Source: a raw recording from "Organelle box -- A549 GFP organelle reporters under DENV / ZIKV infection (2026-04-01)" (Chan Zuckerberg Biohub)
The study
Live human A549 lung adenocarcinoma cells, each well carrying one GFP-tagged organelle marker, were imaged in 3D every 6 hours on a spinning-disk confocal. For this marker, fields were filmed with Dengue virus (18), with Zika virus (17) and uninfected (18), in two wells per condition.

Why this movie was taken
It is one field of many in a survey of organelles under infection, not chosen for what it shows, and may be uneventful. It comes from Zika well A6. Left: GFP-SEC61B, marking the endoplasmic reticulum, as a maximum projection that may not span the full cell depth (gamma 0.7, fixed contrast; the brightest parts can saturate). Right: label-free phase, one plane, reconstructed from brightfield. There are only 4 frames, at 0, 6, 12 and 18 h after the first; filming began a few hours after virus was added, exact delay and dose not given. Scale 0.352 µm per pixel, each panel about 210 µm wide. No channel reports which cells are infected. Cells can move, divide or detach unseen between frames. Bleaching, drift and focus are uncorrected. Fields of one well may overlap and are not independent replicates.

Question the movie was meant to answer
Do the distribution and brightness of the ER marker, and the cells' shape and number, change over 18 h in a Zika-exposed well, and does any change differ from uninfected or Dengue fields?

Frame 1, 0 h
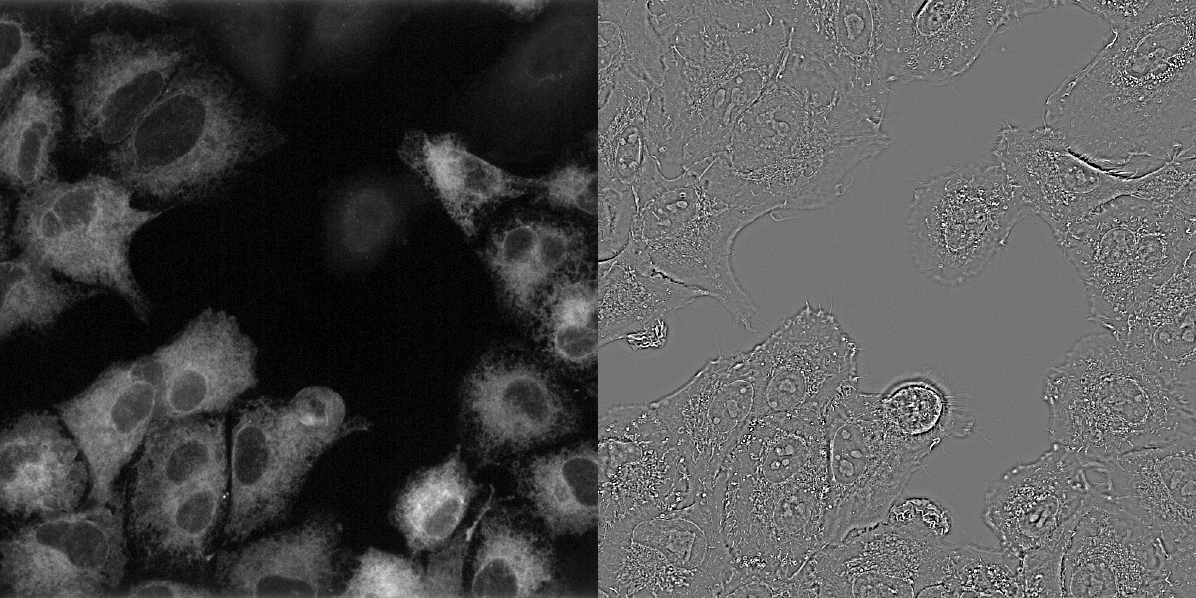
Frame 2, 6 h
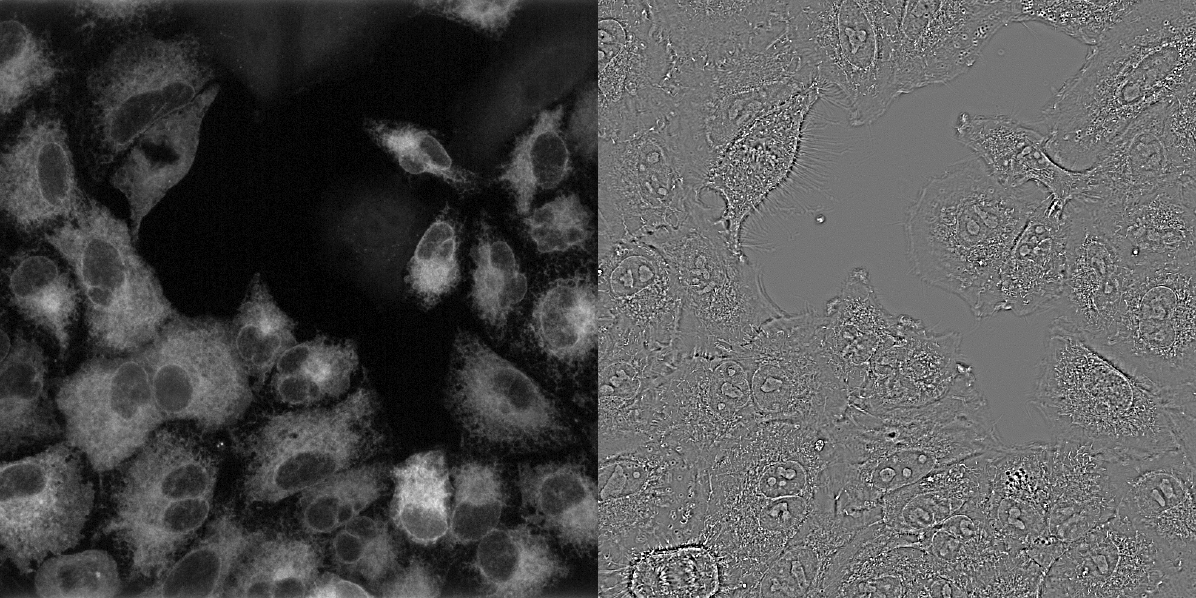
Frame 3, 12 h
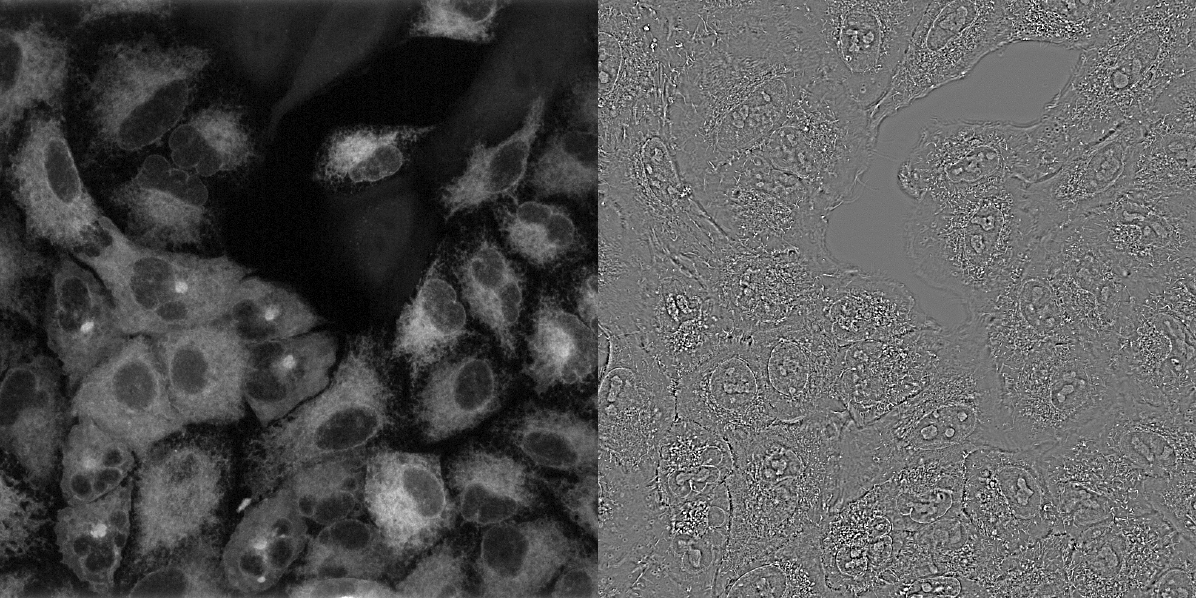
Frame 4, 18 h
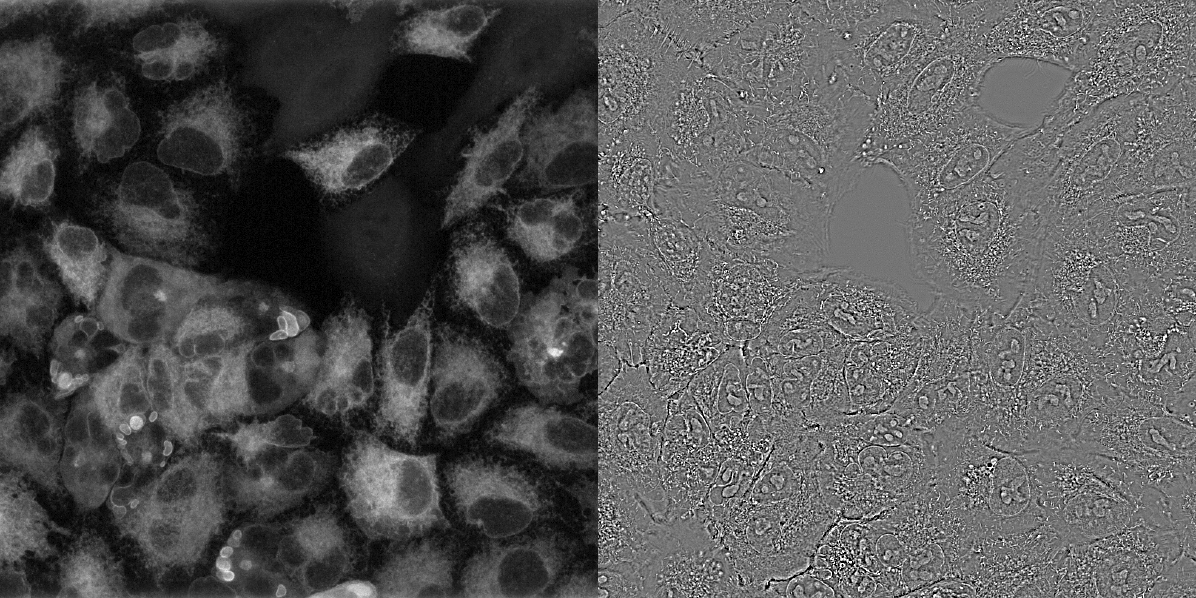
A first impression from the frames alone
Sharp-rimmed, filled SEC61B bodies appear late at the edges of cells with altered ER. At 18 h clusters of oval to petal-shaped bodies carry a crisp SEC61B rim and an interior brighter than the nearby cytoplasm. This does not fit an empty vacuole, whose lumen should exclude the marker. Candidates are stacked or whorled ER, ER-filled blebs, or apoptotic fragments. Established: GFP fused to the cytosolic side of ER membrane proteins can zipper membranes into organised smooth ER, so infection could be triggering stacking that the tag favours. The cluster facing the gap has no obvious matching refractile object in phase, although that is a single plane. The notes leave their identity open, and similar bodies occur in other Zika fields but not in two uninfected ones.

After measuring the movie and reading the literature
Sharp-rimmed ER-marker bodies in Zika-well movies
In 3 of 3 movies from Zika-exposed wells, a marker of the endoplasmic reticulum gathered late into smooth, sharp-edged bright bodies near cell edges; none were seen in 2 uninfected movies, and one doubtful one in the single dengue movie.

The bodies are real; what they are is untested, because no z-stack, membrane dye, infection marker or EM was available. At 18 h, cells in and below the central hazy group carry clusters of oval or petal-shaped objects, a few micrometres across, with a crisp SEC61B edge and an interior brighter than the nearby cytoplasm. They are unsaturated and 1.8-3.4 times brighter than their surroundings once the gamma is undone. At 12 h the same group shows mainly compact spots beside the nuclei.

Are they hollow? A maximum projection adds light to the centre of a shell, so a bright interior alone does not exclude a vacuole. Simulated shells give a centre at 0.24-0.55 of the rim, filled bodies about 1. Region averages give 0.79-1.02, but line profiles give about 0.75-0.8 for the round middle body and only 0.5-0.65 for the gap-facing ones. The round body looks filled; the gap petals could be hollow with haze. The simulation was not calibrated on a real shell. The first reader's exclusion of vacuoles is thus supported for some bodies, not all. Smooth outlines in phase coincide with several bodies, clearest in the lower cluster, which corrects the reader's note.

Rimmed bodies appear in 3 of 3 Zika movies with GFP, from both wells, and in 0 of 2 uninfected movies. The one Dengue movie has many juxtanuclear inclusions and a single doubtful body. The reading was unblinded and the sample is small. Automatic counts do not separate conditions: Dengue scored highest.

The juxtanuclear spot was dimmer at 18 h in 7 of 7 cells or sites matched by eye, but relative to its surroundings in only 4 of 7, so marker moving from spot to bodies is not shown.

My best guess is packed ER membrane formed late in altered cells. Surface blebs are nearly as likely: the bodies sit at margins, have smooth outlines, and nothing places them inside the cell. A role for the GFP tag is possible, and whether tags drive such stacks is disputed.

Published work covers the earlier step: a dense perinuclear ER region with the same marker and virus, and convergence of ER into perinuclear replication compartments. Vacuolization in Zika infection is known. The peripheral sharp-rimmed bodies were not found described in ten searches, with key older papers unopened. Inspecting the original z-stacks and blinded scoring of all 53 fields would decide between these readings.

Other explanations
(1) Surface blebs or lobes of cytoplasm and ER, possibly early death (0.33): marginal position, rows and smooth phase outlines fit; brightness above adjacent cytoplasm does not fit simply, though height and blur could add to it. (2) Dilated ER vacuoles, as in Zika paraptosis-like vacuolization (0.12): gap petals and a dim-centred lobe in ZIKV2_0 are compatible; the round middle body and the uniform ZIKV1_7 bodies are not. (3) Detached or engulfed fragments (0.09): debris in an uninfected field is granular and unrimmed, but no z-stack excludes it. (4) GFP-tag-driven ER stacking without a virus effect (0.06): not seen in 2 uninfected movies; virus plus tag remains possible. (5) Saturation or display artefact: rejected. Maximum projection could make hollow bodies look partly filled, overlay bodies at different heights and make outside objects look inside; it is unlikely to create sharp outlines that phase also shows.

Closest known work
Nearest opened: PMC7708840 (passages), Sec61beta-GFP in ZIKV-infected U87 cells at 48 h, with a dense perinuclear crescent; same marker and virus, no peripheral rimmed bodies in the passages read. PMC10754076 (partly read): live ER imaging in ZIKV-infected HeLa, clusters converge on perinuclear replication compartments, DENV likewise; matches the 12 h spots, not the peripheral bodies. PMC7508361 (passages): ZIKV paraptosis-like vacuolization in myoblasts, citing Monel 2017 (not opened). PMC2737311 (passages): stacked ER; describes Snapp 2003 (not opened) on GFP-driven stacking and disputes it for calnexin; no virus. PMC9640912 (keyword search only): DENV ER reporter, no body-text hits. PMC6971992, a review of Zika and ER, not opened. Left as new: only the late peripheral sharp-rimmed bodies.

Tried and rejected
First detector was non-specific (61-176 hits per frame in every condition). A stricter one still caught ER mesh and missed the gap cluster. The size-filtered one finds the bodies but gives most hits in Dengue (41) and a median centre/rim that does not separate conditions (0.90, 0.96, 0.96 Zika; 1.01 Dengue; 0.99, 1.03 uninfected), so its gallery was read by eye, unblinded. The simulation was not calibrated on a known shell such as nuclei, used an assumed blur and z-step, and its ratio is not identical to the measured one. Spot dimming: raw peak fell in 7 of 7 eye-matched cells or sites, but peak/local median fell in only 4 of 7, and at least one match (bottom left) is far displaced; transfer is therefore not claimed. The zoom in a check used wrong coordinates; one run returned nothing; an eleventh search was refused.

